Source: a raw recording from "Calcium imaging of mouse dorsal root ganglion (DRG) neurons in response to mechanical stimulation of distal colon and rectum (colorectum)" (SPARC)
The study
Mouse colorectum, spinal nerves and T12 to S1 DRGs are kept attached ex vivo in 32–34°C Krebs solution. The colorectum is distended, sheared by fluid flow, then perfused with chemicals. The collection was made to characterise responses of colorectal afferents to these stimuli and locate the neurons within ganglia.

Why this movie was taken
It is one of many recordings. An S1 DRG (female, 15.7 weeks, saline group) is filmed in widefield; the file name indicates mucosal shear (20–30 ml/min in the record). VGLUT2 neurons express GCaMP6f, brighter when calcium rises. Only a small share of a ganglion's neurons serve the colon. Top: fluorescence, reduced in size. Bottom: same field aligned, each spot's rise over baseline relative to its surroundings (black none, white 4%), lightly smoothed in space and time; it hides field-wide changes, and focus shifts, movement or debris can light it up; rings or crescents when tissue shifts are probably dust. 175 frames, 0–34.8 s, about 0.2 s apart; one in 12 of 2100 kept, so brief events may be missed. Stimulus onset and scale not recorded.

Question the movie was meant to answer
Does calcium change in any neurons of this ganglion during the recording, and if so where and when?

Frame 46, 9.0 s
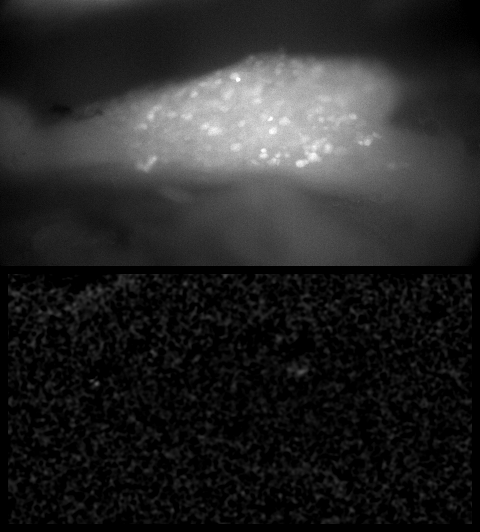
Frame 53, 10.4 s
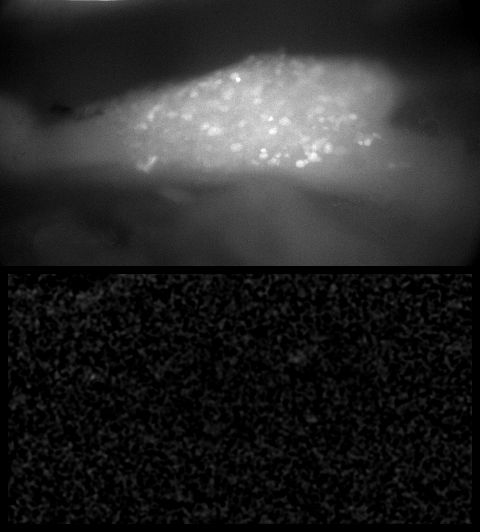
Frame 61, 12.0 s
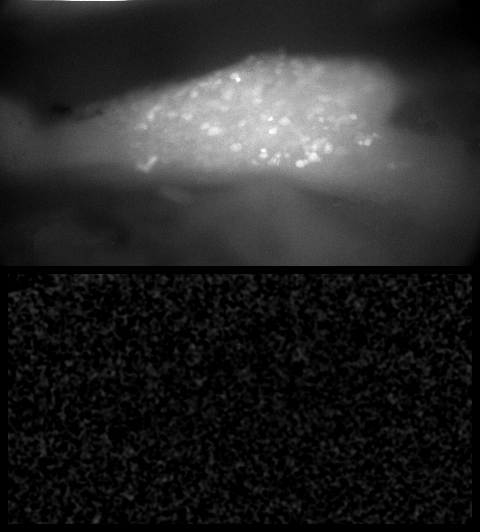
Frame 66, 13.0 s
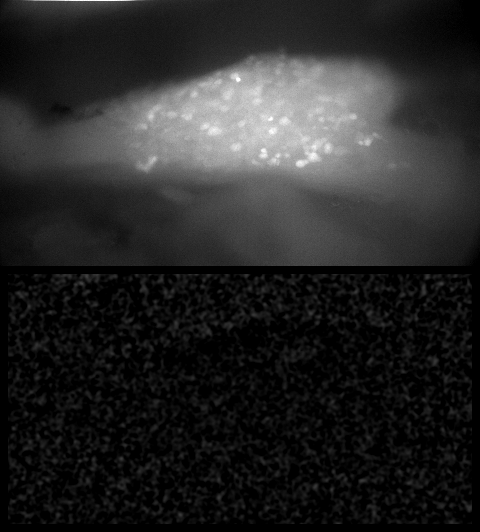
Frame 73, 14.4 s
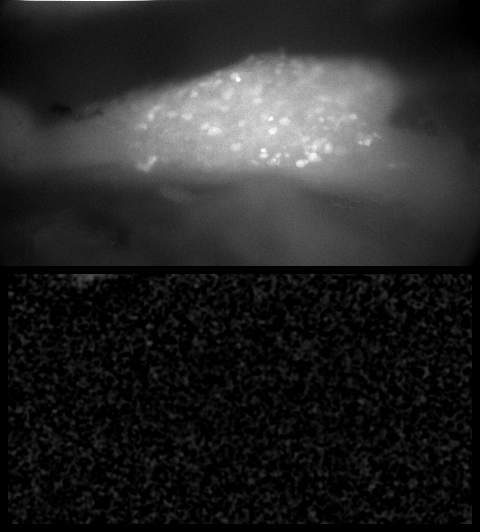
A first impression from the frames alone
One neuron's whole spike-like train falls between two opposite shifts of the ganglion and quickens toward the end. Seen: abrupt, soma-sized rises of about 2 to 4% recur at one fixed site from 11.6 s. They are separate up to 25.4 s, then the signal stays mostly raised until about 30.6 s and is at baseline by about 31.2 s. The ganglion steps one way at 8.8 s and back at 30.8 s, and the cell is silent before and after. Inference: the steps mark flow on and off, and the cell is a colorectal afferent that starts late, speeds up and stops promptly. A late start and growing rate would suggest slowly building wall stretch, sensitisation or epithelial transmitter release more than direct gating by shear onset. The notes say a second shear recording was most active early, so the build-up is not a fixed property.

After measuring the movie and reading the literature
One sacral neuron answers both flow and distension
One sensory neuron in one mouse sacral ganglion is active mainly while the attached gut appears to be flushed, building up late in one recording but starting at once and weakening in the other, and the same spot also lights up in two recordings labelled as probable gut distension, so the build-up is not a fixed property of the cell.

What could not be tested comes first. No valve or pressure log exists, trial order is unknown, and the cell count is one. The only available test of changing gut-wall load, activity against ganglion displacement, proved uninformative.

The cell itself is real. Most neurons in a sacral ganglion do not serve the colon, so a cell active mainly during gut stimulation is informative. In a dim gap of the S1 ganglion it brightens by 2-4% in abrupt, soma-sized events visible in the deposited fluorescence. They start at 10.8-11.6 s, resume at 16.6 s, crowd after 25 s and end by about 31 s. Mean brightness in thirds of the window is 0.31, 0.86 and 1.94%, a gain matched by 0 of 300 control draws. The ganglion shifts at 8.8 s and returns at 30.8 s, but such a shift would change this spot by at most 0.2%. Keeping one frame in 12 makes event counts approximate but cannot create the rise.

The inference that the steps mark flow gains support: the second shear recording also has steps exactly 22 s apart, and valves and camera share one program. This remains inference.

The same spot, within 0.8 pixel, is active in 4 of 4 recordings of the ganglion. In the second shear recording it starts at once and its mean falls from 1.64 to 0.51%, although its fast fluctuations hardly fall. Late build-up therefore holds in 1 of 2 shear trials and is not a fixed property of the cell. In 2 of 2 recordings labelled as probable distension it gives similarly timed bursts (smoothed r = 0.91, reached by 0.3% of control draws). A pure mucosal shear sensor is thus unlikely, and stretch sensitivity is the simplest reading.

Why the time course differs is open. Varying wall load, through contraction or creep, is plausible: in each shear trial a change in firing falls near a small displacement change. But 13.7% and 39% of control spots follow displacement as well as the cell does, and in the main movie firing rises after displacement levels off. Sensitisation, transmitter build-up or carry-over between trials remain possible.

The nearest paper, from the same group, describes spike-like transients under shear and sorts cells by both stimuli; it found no muscular-mucosal cells in S1. This one S1 cell is active in files of both kinds. With labels from file names, and flow that may itself distend the gut, that is a lead, not a contradiction. Pressure logs, repeated flow with known rests, an open outlet and muscle paralysis would decide.

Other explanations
(a) Motion, focus or dust artefact: about 3%. At most 0.6% is expected from a 1 px shift in any of the four files; events are fast and soma-sized at two focal settings. Dust rings are present near the site in the distension files and motion there could not be measured reliably.
(b) Sensitisation, slow build-up of an epithelial transmitter, or carry-over from an earlier flow: about 25%. For: firing rises after displacement levels off, and the load test did not favour load. Against: immediate start and decline in 1 of 2 shear recordings, prompt stop.
(c) Pure mucosal shear receptor: about 8%. Against: activity in 2 of 2 probable distension files, if file labels are right.
(d) Chance spontaneous firing: about 4%. Against: quiet before onset in 4 of 4 recordings and repeatable distension bursts. No unstimulated recording was available.
(e) Muscular afferent driven by incidental distension during flow versus true muscular-mucosal cell: not separable.
(f) lyr1_3 and lyr2_3 as two simultaneous focal planes, as the microscope allows: rejected, since step times differ by about 3.2 s and the traces differ.

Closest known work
Nearest: PMC6513768 (opened), same laboratory and method; 791 neurons, four classes from distension and shear, a typical shear response in Figure 3C (not seen). Same: spike-like transients of about 3% under shear, classification by both stimuli. Differs: it reports muscular-mucosal afferents as absent from S1, while this one S1 cell is active in files of both kinds; it used nifedipine and indomethacin at least in dissection; no repeat-trial timing in the passages read. Left as new: one cell's opposite time courses in two shear trials, and one S1 cell active under both labels.
PMC7991386 (opened): same preparation, as above.
PMC6288476 (opened; review): muscular afferents are activated by contraction; muscular/mucosal afferents answer stretch or contraction and light mucosal distortion, in mouse only in pelvic innervation. Fits an S1 cell; no timing under flow seen.
PMC3791392 (opened by keyword only): stretch-evoked calcium transients in mouse rectal afferent endings with muscle paralysed; stretch, not flow.
PMC6340920 (not opened, abstract): mechanical force on gut epithelium releases serotonin; basis of rival (b).

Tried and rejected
The first raw trace used a wrong vertical offset between panels (8 rows) and showed nothing; corrected in a check.
Displacement as the driver: the lyr2_3 correlation looked strong (0.83, no circular shift as large), but 13.7% of control ROIs reach it and 39% reach the main-movie value, so it is no longer used as evidence.
Ganglion motion in the distension files jumps between two values, perhaps from fixed dust, so firing was not aligned to pressure steps and threshold class was not decided.
Could the excerpting have produced it? One frame in 12 (5 Hz) could miss or merge brief spikes, so event counts and apparent quickening of events are approximate; transients of about 1.3 s are otherwise sampled, and mean and fast fluctuation both rise. Panel smoothing, alignment and clipping at zero are not the cause, as the deposited fluorescence shows the events. Widefield blur means the surround or an out-of-focus neighbour could contribute, and one soma is inferred from size.
Searches for colonic afferent timing under flow or contraction found nothing closer.

